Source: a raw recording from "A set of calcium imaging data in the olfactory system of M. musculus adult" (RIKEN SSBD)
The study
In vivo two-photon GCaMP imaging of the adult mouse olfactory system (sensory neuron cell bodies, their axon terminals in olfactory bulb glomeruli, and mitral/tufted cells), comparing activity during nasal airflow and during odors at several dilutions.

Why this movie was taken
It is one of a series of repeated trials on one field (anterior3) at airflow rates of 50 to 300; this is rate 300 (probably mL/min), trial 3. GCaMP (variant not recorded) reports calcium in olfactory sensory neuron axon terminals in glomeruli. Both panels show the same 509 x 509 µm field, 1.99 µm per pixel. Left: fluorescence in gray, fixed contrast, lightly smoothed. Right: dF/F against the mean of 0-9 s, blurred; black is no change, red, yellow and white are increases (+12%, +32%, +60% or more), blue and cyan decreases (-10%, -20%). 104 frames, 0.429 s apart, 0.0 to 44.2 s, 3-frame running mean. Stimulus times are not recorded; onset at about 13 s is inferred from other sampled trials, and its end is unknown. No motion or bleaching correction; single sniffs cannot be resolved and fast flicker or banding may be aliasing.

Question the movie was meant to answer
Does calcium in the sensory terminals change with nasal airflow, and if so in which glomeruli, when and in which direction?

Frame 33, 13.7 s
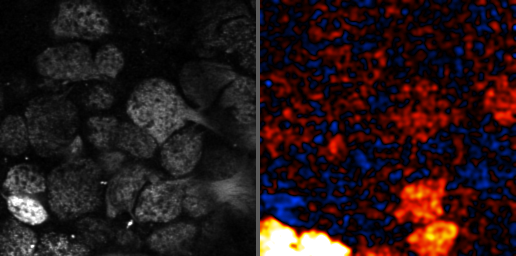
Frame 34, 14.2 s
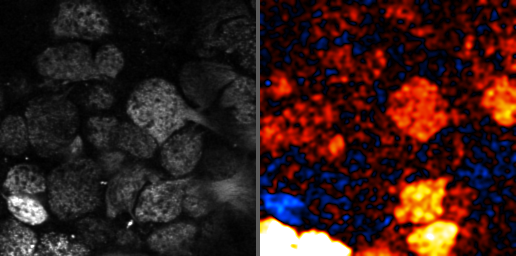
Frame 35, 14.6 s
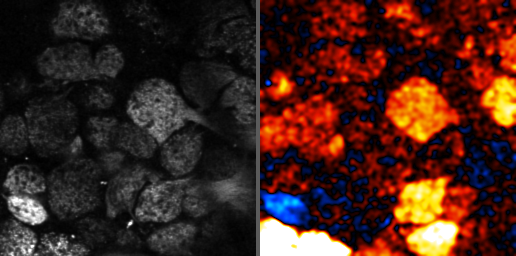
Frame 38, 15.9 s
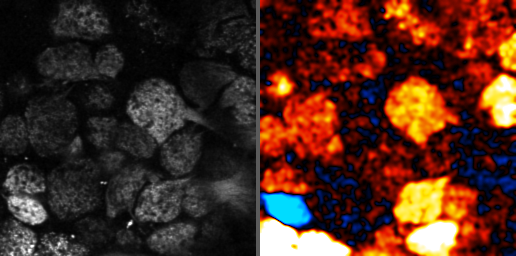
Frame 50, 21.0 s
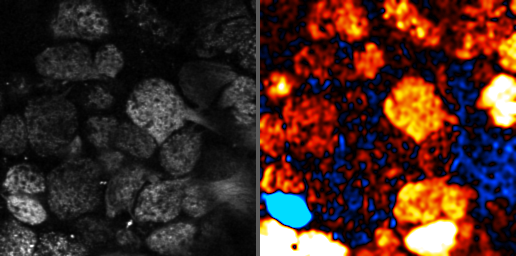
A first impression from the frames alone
The glomerulus with the brightest resting signal loses calcium during airflow while abutting glomeruli gain it. Seen: the terminals dip from 13.3-13.7 s, the same moment excitation starts, pass -20% by 15.9 s, reach about -40% and dim evenly up to the border in the gray panel. They begin to brighten only near 25 s and are near baseline at about 34 s. The abutting glomerulus rises to about +14% and the two just beyond exceed +60%. Inference: high tonic firing or receptor occupancy by an ambient odor is removed or suppressed by airflow. The lack of a visible delay relative to excitation suggests a cause in the nose, not slow lateral presynaptic inhibition, although frame averaging limits this. Recovery is much slower than GCaMP decay elsewhere, so the drive itself probably returns gradually. Local optical change is unlikely because the fall is large and stops at the border.

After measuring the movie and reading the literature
Airflow quiets the brightest smell-input glomerulus
When air flows through a mouse's nose, the one cluster of smell-nerve endings that glows brightest at rest loses roughly a third or more of its calcium signal at the highest flow rate while most neighbours brighten, and it falls again in all six movies examined.

The tests that would establish the cause cannot be run on these files: there is no cell-body imaging, no filtered or zero airflow, no receptor block, no reference dye and no second animal. What follows separates what is seen from what is inferred.

Seen: the glomerulus of sensory terminals that is brightest at rest darkens during nasal airflow in 6 of 6 movies of this field. In each it shows the largest fall of 25 segmented regions. At rate 300 the fall is about 40-42% in the gray panel, starts near 13.6 s, turns around at about 25 s and is nearly gone by 34 s. It averages 19% at 50, 26% at 100 and 31% at 200, with one trial each. It is even inside the glomerulus, keeps its texture and reverses sign at the shared border. In-plane motion is too small to produce it.

The rendering could not have created the fall, but affects its size and timing. Clipping shrinks it; the gray panel's probable black-level subtraction enlarges it, so only a fall beyond 20% is secure in raw terms. The three-frame mean smears onset by almost a second, so a short delay or brief initial rise may be hidden.

The contrast with neighbours is narrower than first written. At 200-300, 14-18 of 25 regions rise and only 1-2 fall. At 100, 6 of 25 fall, including the abutting glomerulus (-8%). One other glomerulus is twice as bright at rest in the rate-50 movie and falls there, though it rises at 300. Yet resting brightness predicts the change only weakly to moderately in the remaining regions.

Inferred: a drop in tonic drive in the nose is my leading explanation (about 60%). The fall is not resolvably later than excitation, and at rate 50 it persists while the two strongest neighbours lose most of their excitation. Presynaptic inhibition remains a serious rival (22%), and slow kinetics may reflect indicator saturation as easily as a gradual change in drive.

The nearest paper opened, PMC13116878, reports stable glomerular differences in basal activity that depend partly on airflow; there, blocking airflow lowers activity. Inhibitory responses of sensory neurons to odors are also known (PMC7335155). What remains is a large, repeatable, flow-graded fall in one glomerulus. The probable source paper could not be opened and its Figure 1D may already show it.

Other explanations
1. Presynaptic (GABA-B or dopamine D2) inhibition from the bulb, 22%; untested. For: strong excitation next door, graded with flow, timing too coarse to exclude it. Against: dissociation from the strongest neighbours at rate 50, and equally close glomeruli rise at 200-300. PMC7335155 cites evidence that GABA-B effects are largely intraglomerular. Sources outside the field are not excluded.

2. Central state or breathing change lowering tonic input, 12%; untested. For: PMC13116878 shows basal activity depends on cholinergic input and airflow, and several regions dip at rate 100. Against: one glomerulus is hit far more than the rest in every movie.

3. Depth shift or other optics, 4%. Against: multiplicative scaling, kept texture, sharp border, small in-plane drift. No z-stack or reference channel.

4. Display, clipping or averaging, under 2% as cause. Clipping shrinks the fall. Black level can inflate its size, but the right panel independently passes -20%.

5. Bleaching: excluded by recovery to within about 5% in 6 of 6.

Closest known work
Nearest opened: PMC13116878. Same: glomeruli differ stably in basal calcium, set partly by airflow-driven and endogenous sensory firing and slightly by ambient odor; some rose or fell slightly with air changes. It cites Iwata 2017 and Carey 2009 for airflow responses in about 50% of glomeruli. Differs: awake mice, another sensor; blocking airflow lowers activity, whereas here added flow lowers the brightest glomerulus. Left as new: a large, repeatable, flow-graded fall in one glomerulus' sensory terminals.

PMC7335155 (opened): mentions inhibitory responses in sensory neurons, more easily detected in glomeruli than cell bodies; odors, with carrier flow constant.

Inagaki, Iwata, Iwamoto and Imai 2020, 'Widespread inhibition, antagonism, and synergy in mouse olfactory sensory neurons in vivo' (not opened; citation): by title, odor inhibition of sensory neurons is known.

PMC3578271 (opened): stated in 2013 that inhibited signals had never been observed in receptor axon terminals; its own inhibited cells are juxtaglomerular.

PMC6597857 (opened): inhalation of clean air suppresses some tufted cells, not terminals.

PMC5676773 (abstract only): odor-evoked inhibition of basal firing in fly sensory neurons.

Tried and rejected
- Clipping as cause: rejected with never-clipped pixels.
- Lateral motion: rejected by registration and simulated shifts.
- Bleaching: rejected by recovery.
- Uniqueness of suppression: rejected at low flow (6 of 25 regions at rate 100, 3 of 25 at rate 50).
- Large percent rises in dim glomeruli from the gray panel: dropped as sensitive to black level.
- Onset ordering: not resolvable; many fits degenerate.
- A faint fall in the right-hand axon bundle (-7 to -9% at 300) was not pursued.

